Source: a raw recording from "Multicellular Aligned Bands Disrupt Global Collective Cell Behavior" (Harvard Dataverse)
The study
The authors confine primary pig aortic valve interstitial cells to microprinted circular collagen islands on soft (~20 kPa) polyacrylamide gels and study how the cells behave as a group. Cell type is inferred from the paper; the files are unlabelled.

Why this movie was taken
It is one of many untreated islands, each imaged about daily on culture days 1-4 so that islands can be compared. Other experiments used faster time-lapse or calcium depletion; neither applies here. By the corrected naming, 28-2 is one of two islands cropped from camera field 28. Single panel, grey 10x phase contrast, no fluorescent marker shown. Nominal island width 400 µm; about 1 µm per pixel (inferred). Four frames at 0, 27.4, 50.8 and 80.1 h; the first is about 24 h after seeding. Standard medium with 10% serum, changed every 48 h; a caspase dye (not shown) was added before imaging. The island was relocated and cropped each day, so position, focus and optical contrast vary between visits, and single cells cannot be followed. Each frame was divided by its smoothed background, then shown at one fixed contrast.

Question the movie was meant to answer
How do the number, shape and arrangement of cells on a confined circular island compare from day to day?

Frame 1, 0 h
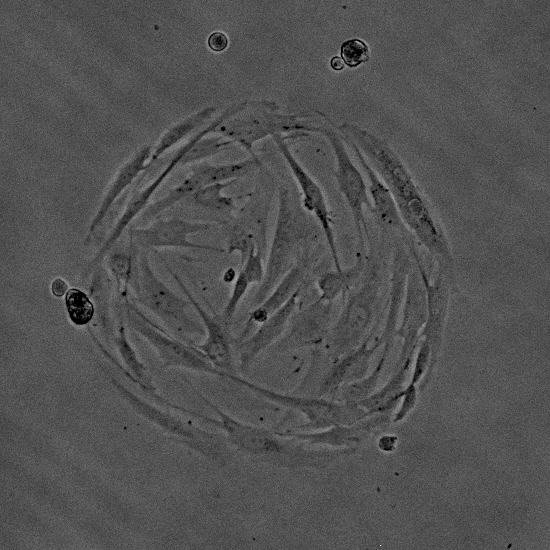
Valve interstitial cells are the fibroblast-like cells that maintain aortic leaflet matrix. They grip collagen through integrins, pull on it with actomyosin, and on stiff substrates or in serum many become contractile myofibroblasts. Here collagen ends at the island's rim and the bare polyacrylamide beyond offers almost no adhesion, so the cells must share a fixed area, pulling on a soft gel and on one another. In other monolayers, traction on the substrate is often higher at the edge and is balanced by tension between the cells inside (PMC13290391), and confined 3T3 fibroblasts line up along a circular edge (PMC8478414). The daily visits ask how proliferation, loss and traction together change cell number, shape and order.

About a day after seeding, the cells have attached, spread and filled out the circle, but they have not packed it. Those at the rim already lie end to end along the boundary as long, curved spindles, which suggests that they sense the adhesive limit. Interior cells are more varied, some broad and thin, others narrow with long processes, pointing in several directions with apparent gaps between them; very thin lamellae could fill some of these. Rounded bodies on and beyond the island are probably unattached or dying cells, though without the caspase signal, death cannot be confirmed. Dark granules within several cells are probably vesicles or ingested debris.

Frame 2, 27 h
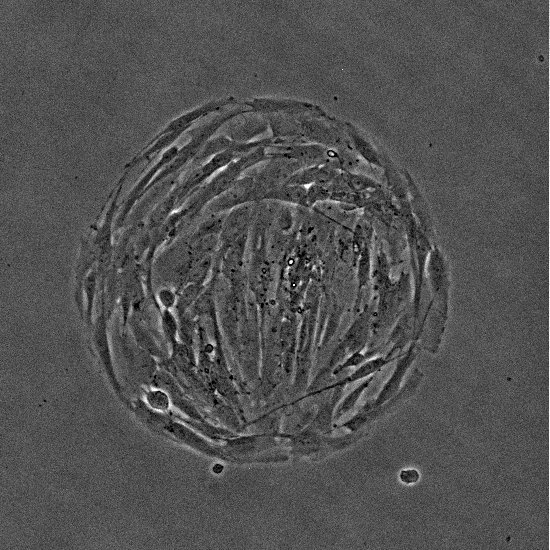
The cells have turned a loosely filled island into a nearly continuous, crowded sheet, while the bare gel still holds them to the same circle. Most interior gaps have closed and narrow cell bodies now lie side by side. Sharper contrast exaggerates this, but the tighter packing looks real. Serum-driven division probably contributed, since 27 h is long enough for many cells to divide, although spreading and late attachment could too.

Crowding has also brought order. Circumferential spindles now form a band several cells deep on one side, so alignment extends inward from the rim. Central cells, previously pointing many ways, share one axis and meet part of that band almost end-on at a sharp curved border. Neighbours probably align by steric contact and shared actomyosin tension, but a straight central domain cannot match a circular edge everywhere.

Two rounded cells within the sheet could be dividing or detaching. Granules are more conspicuous centrally, perhaps vesicles or debris; neither establishes death.

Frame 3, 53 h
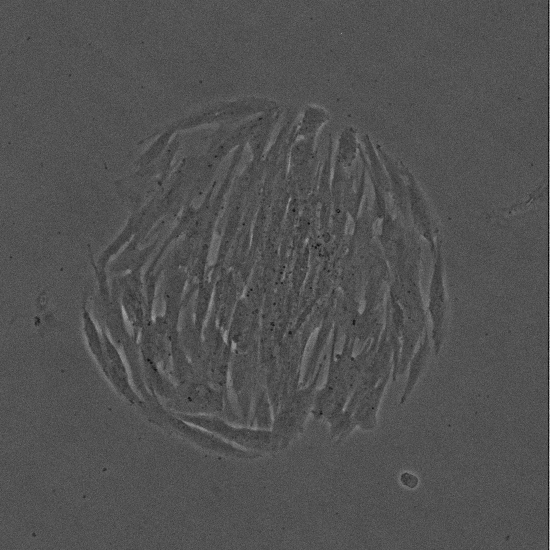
The central domain has won the conflict with much of the rim: cells along a single axis now run almost the full diameter, and the deep circumferential band that capped them a day ago is largely gone. On a scale where 1 is perfect, interior alignment to one axis rose from about 0.5 to 0.9, while alignment with the edge fell from 0.9 to 0.6. The poles lost most of it: many cells there meet the boundary end-on, leaving notches where the rim was smoother, although at one pole a few rim-following spindles still cap the ends of axial cells. One flank keeps its edge spindles. On part of the other, the cells have drawn in to a straight margin about 30 µm inside the circle, which suggests tension along their length or loss of rim cells.

Neighbours probably reoriented each other through contact and shared actomyosin tension, though migration, division or selective loss could also have replaced the band. Confined rat embryonic fibroblasts likewise turn from edge-following to end-on, all around the rim, and need contractility and cell-cell adhesion to do so (PMC8478414).

Slender, lens-shaped spaces now separate many interior cells. If real, they weaken crowding as the sole cause of alignment; pulling along the common axis could narrow cells and part them sideways, though the flatter contrast may hide thin lamellae. The two rounded cells are gone, but whether they divided, respread or detached is unknown.

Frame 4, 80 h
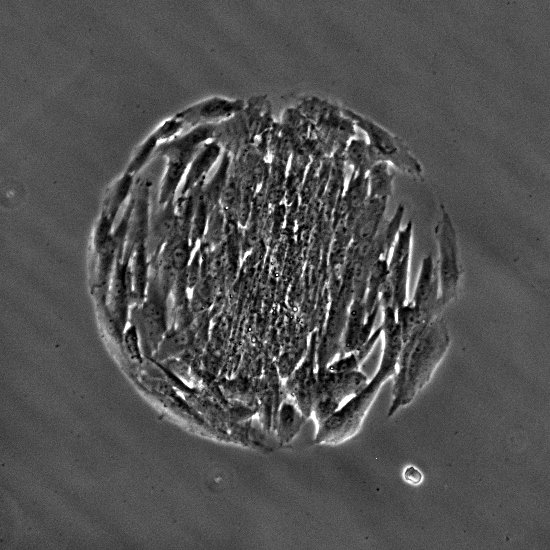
The cells have kept their shared axis for another day, turning by no more than a few degrees, so the alignment looks like a stable collective state. Interior order and alignment with the edge are both about what they were at 53 h, so the rim as a whole has not recovered its old pattern. Both poles still hold end-on cells with a notch in the outline. One pole is now clearly more disordered, with short, oblique or edge-following cells and a broad spindle curving along part of the margin that was notched; the other is mixed mainly at its outermost edge. Spindle cells on small discs elsewhere usually settle into two points of mismatch, with cells following the edge (PMC8767198); end-on cells at these poles depart from that pattern.

The margin is still being remodelled. On the flank that had drawn inside the circle, a chain of cells again lines the edge, by respreading, division or migration. The opposite flank is now the sparser one: a space without visible cell bodies opens to the rim between edge spindles and interior, with a deep notch below, near a shallower indentation at 53 h. Contraction or cell loss could explain it, and a very thin lamella could remain.

The central cells are tightly packed, with the wider spaces there reduced to slits, so crowding may still help hold them parallel; sharper contrast contributes to this impression. A rounded body on the gel has stayed put without spreading since 27 h, consistent with poor adhesion there.

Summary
Valve interstitial cells grip the collagen island, pull on it and one another, and cannot readily spread onto the bare gel. Adhesion, contraction, neighbour contact and probably division together set how many cells share the circle and which way they point.

At 0 h the cells had spread across the island, with spindles following the rim and a loose, mixed interior. By 27 h they formed a nearly continuous sheet: a circumferential band several cells deep capped a straight central domain. By 53 h that band was largely gone and one axis ran almost from edge to edge; cells met the rim end-on at the poles, and part of one flank had drawn inside the circle. At 80 h the axis persisted in a tightly packed centre. That flank was lined with cells again, the opposite one had opened up, and one pole had become more disordered.

The island thus moved from rim-guided order to a shared straight axis that overrode the circular edge mainly near two poles. Contact guidance and shared tension probably drove this, but neither was measured.

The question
Partly answered. Arrangement is clearest. On a scale where 1 is perfect, interior alignment to one axis was about 0.1, 0.5, 0.9 and 0.9 on the four days, while alignment of rim cells with the edge was about 0.9, 0.9, 0.6 and 0.6. Shape shifts from broad and varied at 0 h to mostly narrow and parallel, with some shorter polar cells at 80 h. Number appears to rise between 0 and 27 h, and the 80 h centre looks densest, but overlapping cells and changing contrast prevent reliable counts, and division cannot be separated from spreading or loss. Three other untreated islands followed the same broad course, gaining interior order by 53 h and losing edge alignment by 80 h, so the sequence is not peculiar to this island.

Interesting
The central axis visible at 27 h stays within about 5° through 80 h, as if an early domain templated the island. Between the same days two other islands turned by no more than about 10°, but a third turned by more than 20°, so templating remains a guess. Hourly imaging of many islands, with nuclei labelled, could test whether early direction predicts the final axis.

The margin keeps changing: polar notches and a withdrawn flank at 53 h, then that flank refilled and the opposite one open at 80 h. Two other islands also had notched edges by 80 h, one deeply. Uneven tension may peel cells from the edge, as confined rat embryonic fibroblasts pull inward on soft substrates (PMC8478414), though death or migration could do the same. The openings are fairly certain, the cause is not. Traction microscopy, caspase imaging and mild myosin inhibition would separate these.

Dark granules occur across the island but are somewhat denser toward the centre from 27 h onward. They could be lysosomes, lipid, ingested debris or early mineral. The bias is only moderately certain, since focus and cell texture affect what is seen; the identity is unknown. Lysosome, lipid and calcium stains, with caspase imaging, could distinguish them.

